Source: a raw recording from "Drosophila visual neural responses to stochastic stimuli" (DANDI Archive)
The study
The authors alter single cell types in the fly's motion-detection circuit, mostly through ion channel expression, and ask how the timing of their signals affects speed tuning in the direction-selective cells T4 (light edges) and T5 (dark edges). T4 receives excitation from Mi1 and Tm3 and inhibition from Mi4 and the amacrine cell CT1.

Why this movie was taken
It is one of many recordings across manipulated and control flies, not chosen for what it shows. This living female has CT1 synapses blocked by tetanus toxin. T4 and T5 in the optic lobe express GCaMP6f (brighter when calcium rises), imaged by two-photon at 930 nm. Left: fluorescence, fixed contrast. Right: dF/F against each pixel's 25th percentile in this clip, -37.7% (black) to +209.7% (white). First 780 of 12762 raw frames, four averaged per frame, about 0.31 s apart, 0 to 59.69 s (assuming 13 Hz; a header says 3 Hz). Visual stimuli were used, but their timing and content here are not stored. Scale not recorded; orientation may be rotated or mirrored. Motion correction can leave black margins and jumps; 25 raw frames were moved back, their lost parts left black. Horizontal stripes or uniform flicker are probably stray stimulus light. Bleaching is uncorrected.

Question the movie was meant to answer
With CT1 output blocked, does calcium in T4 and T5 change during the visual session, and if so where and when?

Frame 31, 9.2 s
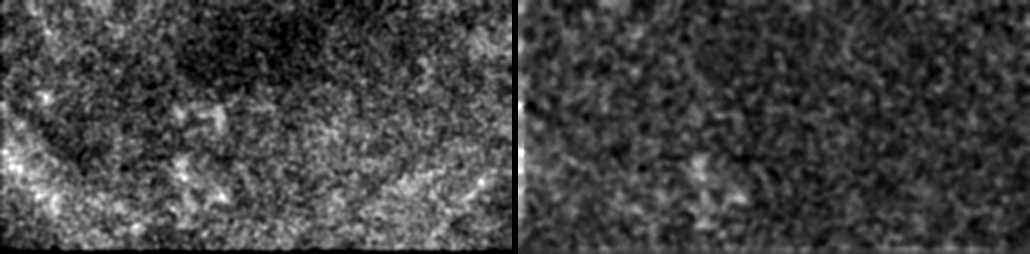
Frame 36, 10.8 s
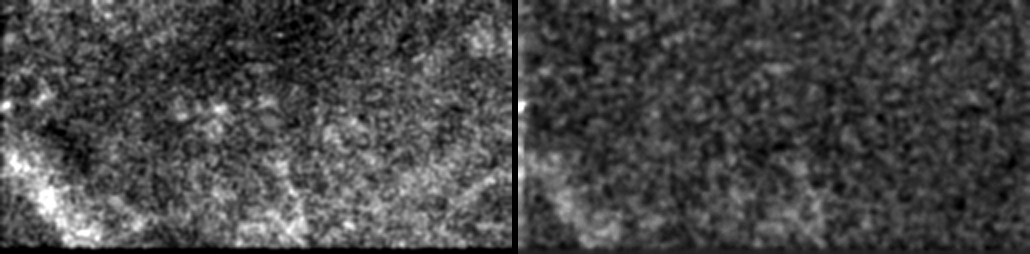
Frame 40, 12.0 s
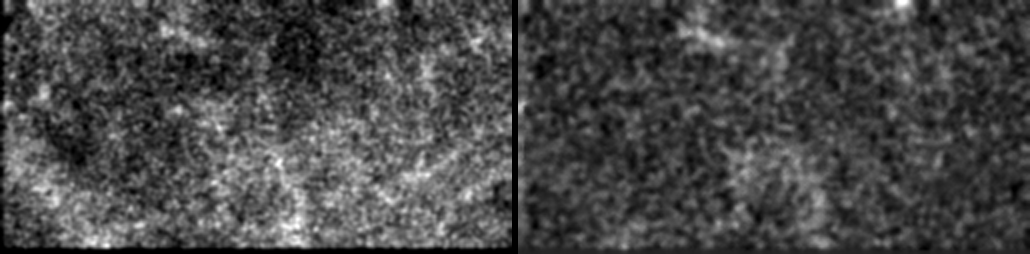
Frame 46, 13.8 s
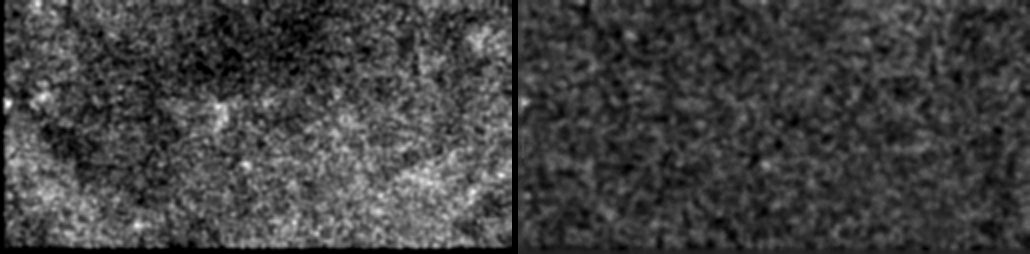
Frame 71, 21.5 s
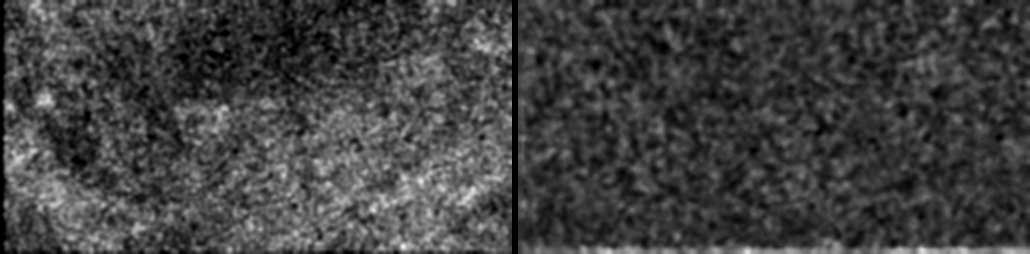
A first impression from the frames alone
The second light rise is about twice as fast as the first and evokes the stronger, more compressed response. Seen: the stray light rises over about 4 s in the first cycle (8-12 s) but about 2 s in the second (33-35 s). In the first, one end of the band is bright at 10.2 s and the far end only later. In the second, the band goes from faint at 34.2 s to raised along most of its length by 34.8 s, and other sites reach the top of dF/F. Known: T4 and T5 are speed tuned, and CT1 block is being tested for its effect on this tuning. Inference: the two rises may be edges moving at different speeds. The light falls also seem to differ in duration. Two trials cannot separate speed from direction, contrast or trial variation.

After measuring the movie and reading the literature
Fast second light rise is mostly cell activity
In one fly the second of two bright-edge responses really was stronger and briefer, but the apparently faster brightening behind it is mostly nerve-cell activity in the spot used as a light meter, and in two other flies of five opened the two edges clearly swept the tissue in opposite directions at similar speeds.

First, what could not be tested: the stimulus log, the rest of the recording and the source Methods are unavailable, so edge speed and direction are inferred. In this fly the direction-reversal test did not pass its null.

T4 and T5 cells report motion in one direction at one place. A moving edge should therefore send a wave of calcium across the tissue, and another direction should recruit other cells. The first reader saw a faster light rise with a stronger, tighter response and proposed a faster edge.

The response difference is real in 1 of 1 movie, with one trial each: 1.2 s wide against 3.1-3.7 s, and more than twice as tall, however stray light is subtracted. None of the four other measurable movies shows such compression, and only one (other4) has a larger second response regardless of method.

The faster light rise does not hold. The dark gap overshoots and falls back, and the overshoot is concentrated in patches while neighbouring patches show none. That is what lit-up cells look like; stray projector light should be even. Where cells contribute least, ramp durations in this movie are too noisy to rank with confidence. Across the other movies the second ramp is not consistently shorter (0 of 5), though single regions in other3 and other5 lean that way.

The timetable of rises and falls looks the same in all six movies. In other4 and other6 the wave crosses one way in the first rise and back in the second, at similar steepness, beyond a spatial-shift null. Other5 is marginal, other3 shows no reversal and other2 cannot be measured. In the main fly, reversal comes from differences between regions, its slope is half of that expected for equal speeds, and its second dark edge does not repeat its bright edge's direction.

The best-supported reading is a shared set of similar-speed edges in different directions, sampled by different subtypes. It is firm for two flies and only likely for this one. A speed difference, the animal's state or the imaging plane could still shape this fly's response. CT1 is not implicated: the other measurable CT1-blocked fly lacks the effect.

Processing: averaging four frames gives 0.31 s steps, so the band's 0.3 s travel is at the resolution limit; the dF/F display can exaggerate saturation in dim areas, but raw fluorescence shows the same difference. Sixty seconds of excerpt supplies just one trial per edge. The nearest opened paper, PMC13211874, opens recordings with constant-speed edges in four directions. Only this fly's unexplained tight response is left.

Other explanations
1) Edges at different speeds (first reader): for, main compression and slope -0.52; against, other4 and other6 show equal reversed sweeps on the same timetable, and the low-overshoot gap and right side show no reliably faster second ramp. About 10%, since the stimulus log is missing and main alone cannot exclude it.
2) Trial variation, animal state or movement: one trial each; no large frame shift visible in the frames of either rise. About 25% as main cause of the response difference.
3) CT1 block acting on one direction: for, the only strongly compressed fly is CT1-TNT (1 of 2 measurable CT1-TNT flies); against, other3 (CT1-TNT) has rise-2 FWHM longer, not shorter. About 5%.
4) Oblique or unequal sampling of the retinotopic map by the imaging plane: for, band and upper-left site are ordered differently in the two rises; untested. About 10% alone, also part of the best explanation.
5) Bleaching: would lower the second response. Under 2%.

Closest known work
PMC13211874 (opened passages), nearest: T4/T5 recordings always start with ON and OFF edges in four directions at 20 deg/s to identify terminals. Same: constant-speed edges in several directions at the start; differs: another lab, C2/C3 silencing, no such single-trial contrast in the passages read.
PMC8769539 (opened passages): GCaMP6f in T4/T5 terminals, 20 deg/s edges, retinotopic maps of direction tuning; no CT1 block in the passages read.
PMC5047565 (opened passages): gratings in four directions activate separate lobula plate layers; GCaMP5, no edges.
PMC8371135 (opened passages): CT1 as a T5 input; edge speed not covered in the passages read.
PMC5582866 (search hit only): four cardinal T4/T5 subtypes.
Left as new: only one fly's tight second response, from one trial and without a known cause.

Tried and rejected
Dark-gap mean as light trace: patchy calcium. Low-percentile traces: still carry transients. Automatic least-transient blocks: fits failed in other2, other5, other6. Main bottom corners: noisy, 2.4 vs 2.5 s and 1.4 vs 9.3 s with wide errors. My earlier claim that the second response is weaker in other5 and other6: withdrawn, depends on light subtraction. My earlier claim that dark edges always follow the bright edge's direction: narrowed to other4 and other6, with other5 poorly fitted and main against. Plane fits in other3 and other5: low R2.

